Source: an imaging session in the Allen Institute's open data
# Inhibitory cells that wait for the mouse to settle

Most inhibitory neurons in the visual cortex of this mouse became more active when it ran. About two dozen, most of them in or just below layer 1, followed another rule. They were strongly active when there were pictures on the screen and the animal was at rest. Either condition alone usually did little. Once a long run had quietened them, they took tens of seconds to return.

These cells were the most striking part of a wider difference between rest and running. At rest, the inhibitory network answered a repeated flash weakly and then echoed it. During running it answered more than twice as strongly, with no echo. A second division ran through the depth of the tissue: many superficial cells preferred a blank screen, while cells driven by pictures were commoner deeper down.

## The circuit and the experiment

Cortical inhibition comes from several families of neurons. Parvalbumin cells inhibit the bodies of excitatory neurons, and somatostatin cells inhibit their dendrites. VIP cells mainly inhibit other inhibitory cells. Neurogliaform cells, common in and just below layer 1, spread a slow inhibition over the dendritic tufts that receive feedback from other areas.

In this adult male mouse, inhibitory neurons of all families made the calcium indicator jGCaMP8s. The recording therefore shows them working side by side, but cannot name any cell's family. It followed 576 cells for 75 minutes in a column of primary visual cortex 400 µm wide, at eight depths from 30 to 300 µm. Activity is given as percent above a cell's baseline fluorescence, and differences as percentage points.

The head-fixed mouse could run freely on a disc. It saw five minutes of grey, an hour of flashed photographs, five more minutes of grey, and a 30-second film played ten times. Each photograph appeared for a quarter of a second, every three quarters of a second, and repeated until another of the eight replaced it. Licking after such a change earned water. About one flash in 25 was omitted. By the training protocol, this was the day on which a new set of photographs replaced the learned ones.

The mouse worked unevenly and caught 72 of 235 changes. For one 14-minute lapse it mostly ran, and missed 78 changes in a row. Outside that lapse, when it had not just been licking, it responded to 48% of changes and 19% of repeats. Because it both worked and idled while running, movement can be partly separated from engagement.

## A small group needs both pictures and rest

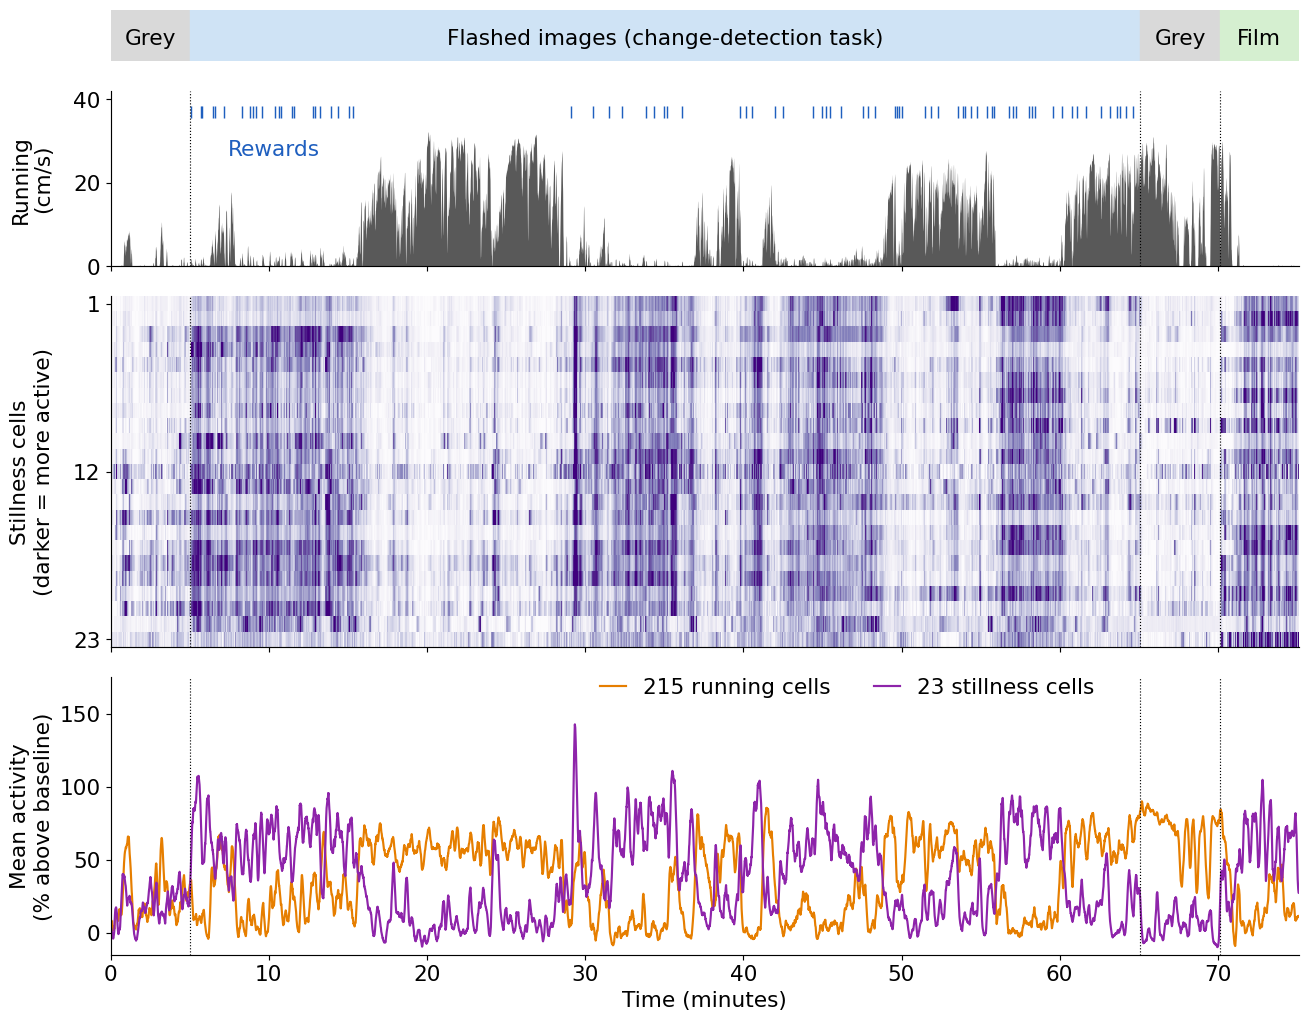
Running raised the activity of 393 cells (68%) and lowered that of 68 (12%), beyond what chance alignment of slow signals would give. Cells kept their preference from the first half of the task to the second (correlation 0.86). Call the 215 cells whose correlation with speed exceeded 0.4 the running cells, and the 23 below −0.4 the stillness cells. The figure shows the two groups trading places for an hour. It also shows that rest was not enough: the mouse sat through most of the opening grey period, and the stillness cells stayed low until the photographs began.

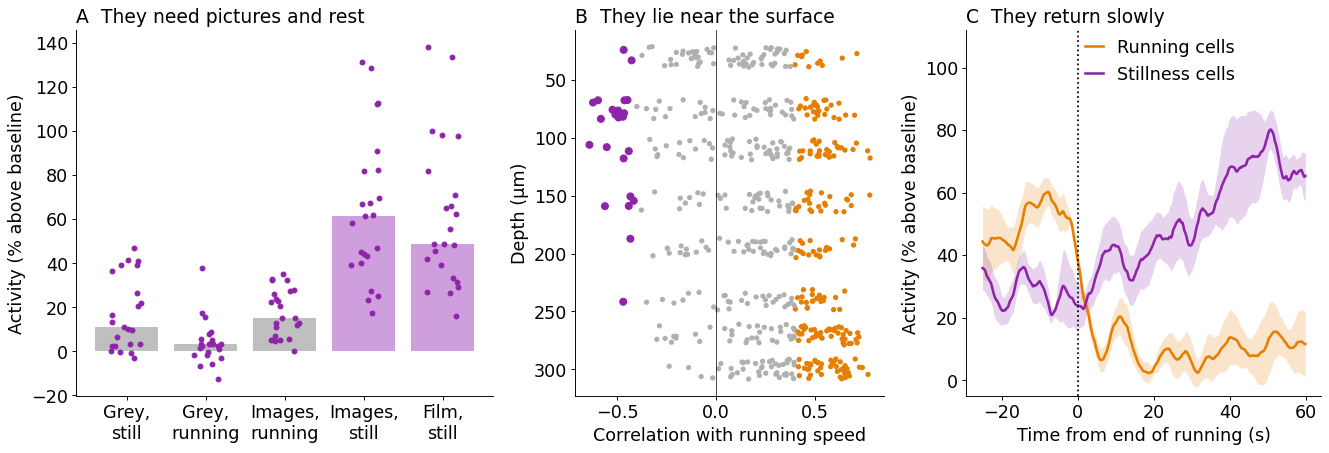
The median stillness cell stood 61% above baseline when the mouse rested in front of the photographs. It stood at 15% when the mouse ran in front of them, and at 11% when it rested in front of grey (panel A; each dot is a cell). The film gives an independent test, since it played no part in singling these cells out. With the mouse at rest, 22 of the 23 were more active during the film than during the opening grey, at 49% against 11%.

The group was superficial. Twenty-one of its members lay at 155 µm or above, and eleven at 75 µm, near the lower edge of layer 1. There they made up 14% of the cells (panel B).

Engagement does not explain them. They were low during the idle run (11% on average), but also during later runs in which the mouse was earning water (17–18%). They were high through 100 seconds of film without a single lick. Nor is it likely that running pushed them out of focus, since they were just as dim in a motionless mouse facing grey. During running their uncorrected fluorescence fell by 15%, while the surrounding mesh of fibres brightened by 3%.

The simplest mechanism is a visual drive combined with a brake that comes on in the active state. Some drive survives the brake: during running, these cells stood at 15% with photographs but only 3% with grey. They also broke through now and then, exceeding 50% for 8% of the time spent running in the task, against 70% of the time at rest.

## The stillness cells move together, and return slowly

Even within periods of rest, the stillness cells rose and fell as a unit. From second to second the typical pair had a correlation of 0.63, against 0.11 between a stillness cell and another superficial cell. The bond remained (0.62) once fluctuations common to the whole population were discounted. The cells did not form a clump. The typical pair lay about 210 µm apart, with other kinds of cell between them, although closer pairs were more alike.

Their timing was also distinctive (panel C). After six long runs, the running cells lost most of their activity within five to ten seconds. The stillness cells averaged 26% in the first five seconds, 38% at 10–20 seconds and 70% at 45–60 seconds. Single recoveries were uneven, first nearing the resting level after 5 to 50 seconds, typically about 25. Brief pauses within a run left them low. Running cells best reflected about the last second of movement, and stillness cells roughly the last ten. The indicator does not impose this delay, because on one occasion the same cells rose by about a hundred points in three seconds.

These cells therefore seem to follow a state that outlasts movement, perhaps arousal. The pupil was not available to confirm this. Other work offers candidates for their identity. Bugeon and colleagues (Nature, 2022) matched activity to gene expression in this part of cortex. They found that one neurogliaform subtype, Lamp5-Lsp1, and a putative layer 1 VIP type were more active at rest than during running, as were parvalbumin basket cells. Across subtypes, a preference for rest went with inhibitory receptors for acetylcholine, a transmitter that rises in active states.

My guess is that most stillness cells are such neurogliaform cells, held down by acetylcholine and released as it fades. Shared input or electrical coupling could bind them together. If so, they would damp the dendritic tufts of excitatory cells mainly when a resting animal has something to look at.

## At rest, the network echoes repeated images

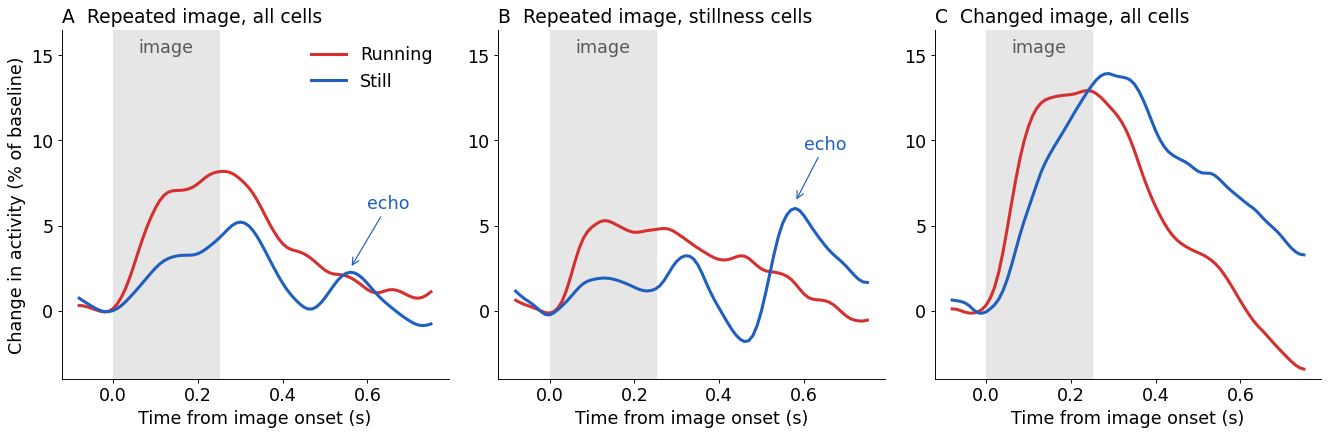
During running, a repeated image evoked one wave of activity, which reached half its height in about 70 milliseconds. At rest the wave took about 110 milliseconds, peaked at 0.30 seconds and fell back. Then, with the screen blank, it rose again to a second peak at 0.56 seconds (panel A). The spacing corresponds to a rhythm of about 4 Hz.

This echo was detectable in 70% of cells at rest and 5% during running, and it occurred at every depth. It stood 1.3 points above the troughs on either side. In the stillness cells it was nearly three times that size, and exceeded their response to the image itself (panel B). The surrounding fibres carried it too, but 46% of cells kept it even when that background was subtracted in full.

The echo did not appear after an omission, and was not evident after a changed image. Licking did not cause it, since it was larger away from licks. Seven of the eight photographs evoked it. The film, which has no regular flashes, also brought out a modest 4 Hz fluctuation at rest that was absent on grey.

Stimulus-evoked rhythms near 5 Hz are known in mouse visual cortex, and have been linked to familiarity (Journal of Neuroscience, 2021; PMC8018737). Here the echo was at full size in the first minute and a half with the new photographs, and did not grow. It depended on the animal's state rather than on experience gained during the hour. A rebound in the loop between thalamus and cortex is a plausible source, although a delayed response to the image's disappearance could contribute.

The echo and the stillness cells need the same two conditions. Across periods of rest, the echo itself barely tracked the level of the stillness cells (correlation 0.12). The overall strength of the 4 Hz rhythm in other cells did track it (0.35, beyond chance). Both may reflect one resting state, without either driving the other.

## Running amplifies repeats but hardly enlarges changes

Repeated images lifted 402 cells by more than two points, about half of those in the top two planes and 87% of those at 240 µm or below. Running enlarged the response in 97% of these cells, raising the median from 3.1 to 7.8 points.

A changed image was treated differently (panel C). It evoked a larger response than a repeat in 78% of all cells, and that response was nearly the same size in both states: 11.1 points during running and 9.9 at rest. Running brought it forward by about 50 milliseconds, and its longer tail at rest came largely from trials with licking. Averaged over all cells, a change evoked 3.5 times the repeat response at rest, but only 1.7 times during running. Only 32 changes fell in complete rest, so the first ratio is approximate.

Running apparently does not multiply all visual input by one factor. It may instead relieve the suppression that sets in once an image repeats, or the response to a change may already be near a ceiling.

The change signal said little about what the mouse would do. It averaged 10.7 points for caught changes and 10.5 for missed ones. On held-out trials, the pattern across cells identified the new photograph 87% of the time, against 12.5% by chance. It flagged 96% of caught changes and 88% of those ignored during the long lapse, with 10% false alarms. The mouse's failures probably arose mostly beyond this circuit.

The change response shrank from 13.3 points in the first ten minutes to 9.5 in the last ten. That could be fading novelty. However, responses to repeats also shrank and the focus drifted, so learning cannot be isolated.

## Superficial cells climb when the pictures stop

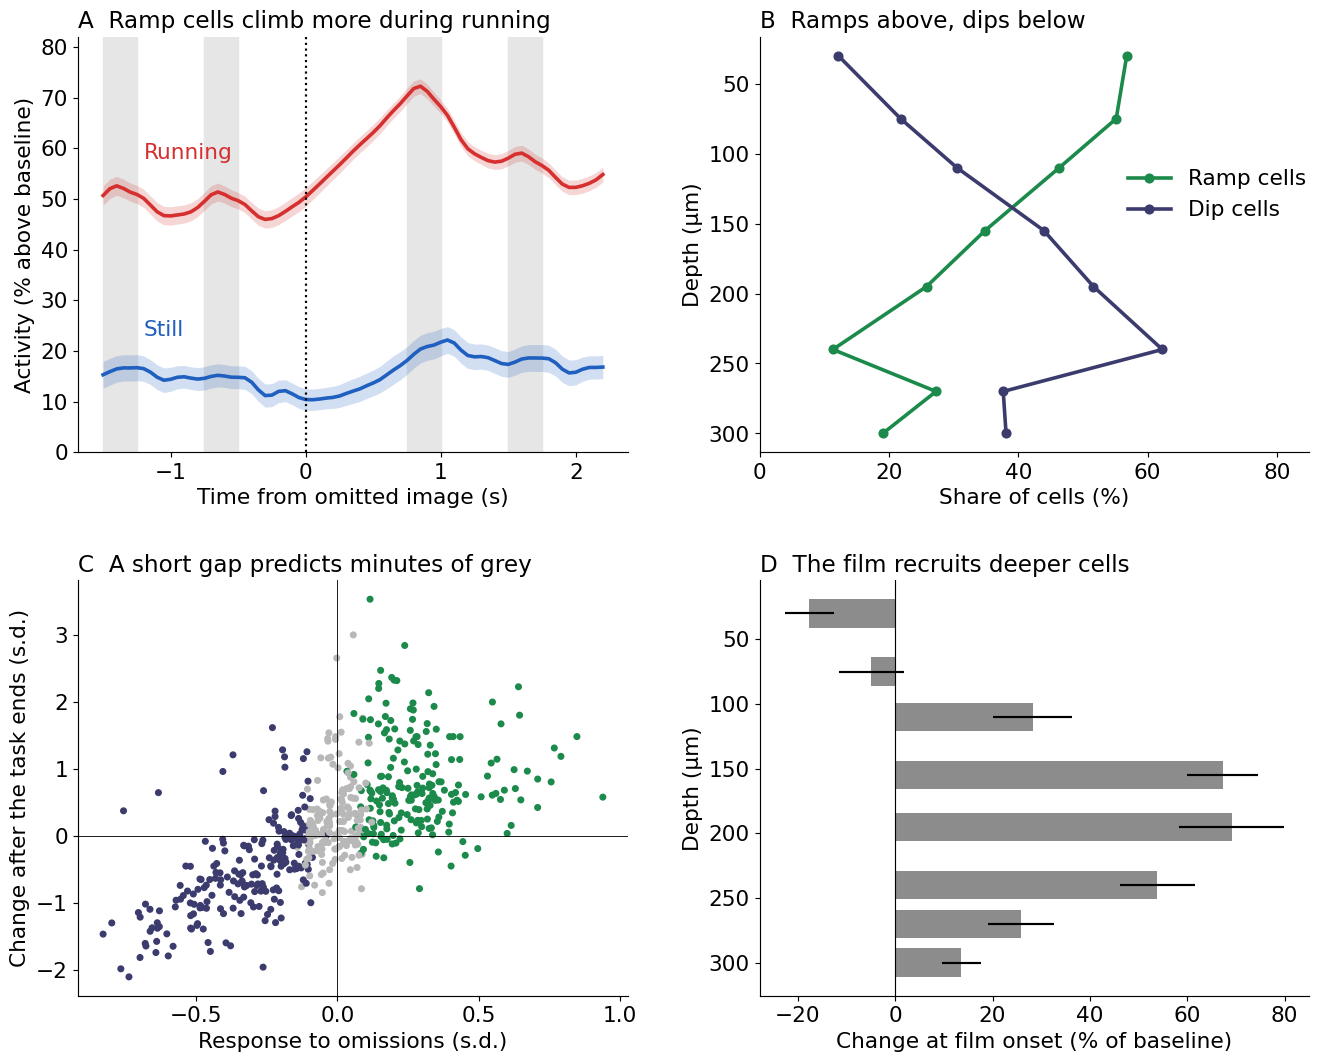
An omitted flash split the population. In 205 ramp cells, activity climbed through the gap until the next image cut it short. In 206 dip cells it fell. The two kinds were layered (panel B). Ramp cells made up 56% of the top two planes and 21% of cells at 195 µm or below. Dip cells rose from 12% at the surface to 62% at 240 µm, and were less common again below that.

The ramp depended on state. It gained 18 points in 0.7 seconds during running and 7 at rest (panel A; grey bands are images). During running it was the same size whether the mouse was working or idling, and it did not grow over the hour.

Such ramps are often read as expectation of the missing image. Here they look more like a preference for grey. During running the climb began about 0.2 seconds after an image vanished, before an omission could be noticed. When the task ended, 90% of ramp cells were more active over the next two minutes of grey than over the previous two of flashes, comparing running with running. Meanwhile 83% of dip cells were less active.

Across cells, the response to a brief gap predicted this lasting shift with a rank correlation of 0.72 (panel C, scaled to each cell's variability). It also predicted the preference for the opening grey period, before any flash had been shown that day (0.54).

The probable mechanism is release from inhibition. On this account, pictures drive the dip cells, which hold down the ramp cells, while running supplies the excitation that lifts the ramp cells once they are released. Somatostatin cells are good candidates for the first role. They and VIP cells inhibit each other, and in auditory cortex they also control sensory responses of layer 1 neurons (Neuron, 2018; PMC6226614). Recent work in passive mice likewise attributes ramps to relaxation from the preceding stimulus (Science Advances, 2026; PMC13496207).

The abundance of ramps on this day is still unexpected. In the same task, identified VIP cells ramped with familiar photographs and showed little omission activity with new ones (eLife, 2020; PMC7043888). Many of the ramp cells here may belong to other layer 1 families. Running may also expose a ramp that is weak at rest.

## The film shifts inhibition to deeper cells

The start of the film tested this arrangement with continuous pictures. The mouse stopped briefly and then resumed its previous speed (26 against 27 cm/s). About six seconds in, the population reached its highest activity of the whole session. Even the stillness cells briefly neared 70%, despite the running.

The surge was sharply layered (panel D). Between 3 and 13 seconds after onset, cells at 155 and 195 µm gained almost 70 points on average and those at 300 µm only 13, while those at 30 µm lost 18. Among dip cells 93% rose, and among ramp cells 62% fell. The more a cell had dipped during omissions, the more the film excited it (rank correlation 0.66).

This fits the idea that picture-driven cells in layer 2/3 suppress those above them. It happened only once, however, and startle probably added to the surge. Changes in blood flow may also have dimmed the top plane.

## Some cells fall quiet with pictures, others fire in rare bursts

Seven ramp cells at 30 µm did the opposite of the stillness cells when the task began. They averaged 71% above baseline through the opening grey period. They lost most of that activity within eight seconds of the first photograph, and averaged 17% over the next five minutes. In the closing grey period they recovered only to 30%, perhaps because that plane had drifted. Nine cells at 110–270 µm also lost more than 35 points when the task began, so the seven are probably extreme cases of the suppression described above. They suggest that the onset of a stimulus hands inhibition from one set of cells to another.

A few other surface cells were nearly silent except in rare bursts, some reaching 200% above baseline. Three episodes stood out, lasting 56 seconds in all, and about 20 of the 152 cells in the top two planes reached their session maximum within them. The disc was almost idle, and two episodes coincided with long trains of unrewarded contacts with the lick spout. Grooming is one guess. Every depth brightened, and the two rival groups were active together: running cells averaged 43% and stillness cells about 100%, including their session peak. Calm is therefore unlikely to be the only thing that releases the stillness cells.

## What one session can support

These are correlations in one column of one mouse. The focus drifted by 7 to 14 µm, most in the upper planes, which weakens comparisons between early and late activity. It cannot readily explain effects that reversed each time the mouse started or stopped. The stillness cells are also the far end of a continuous range, so their number depends on where the line is drawn.

The firmest conclusion is that rest does not simply turn inhibition down in this cortex. It changes which cells supply it, and a small superficial group stays strongly active only when rest and vision coincide. Identifying those cells by their genes would test the neurogliaform guess directly.

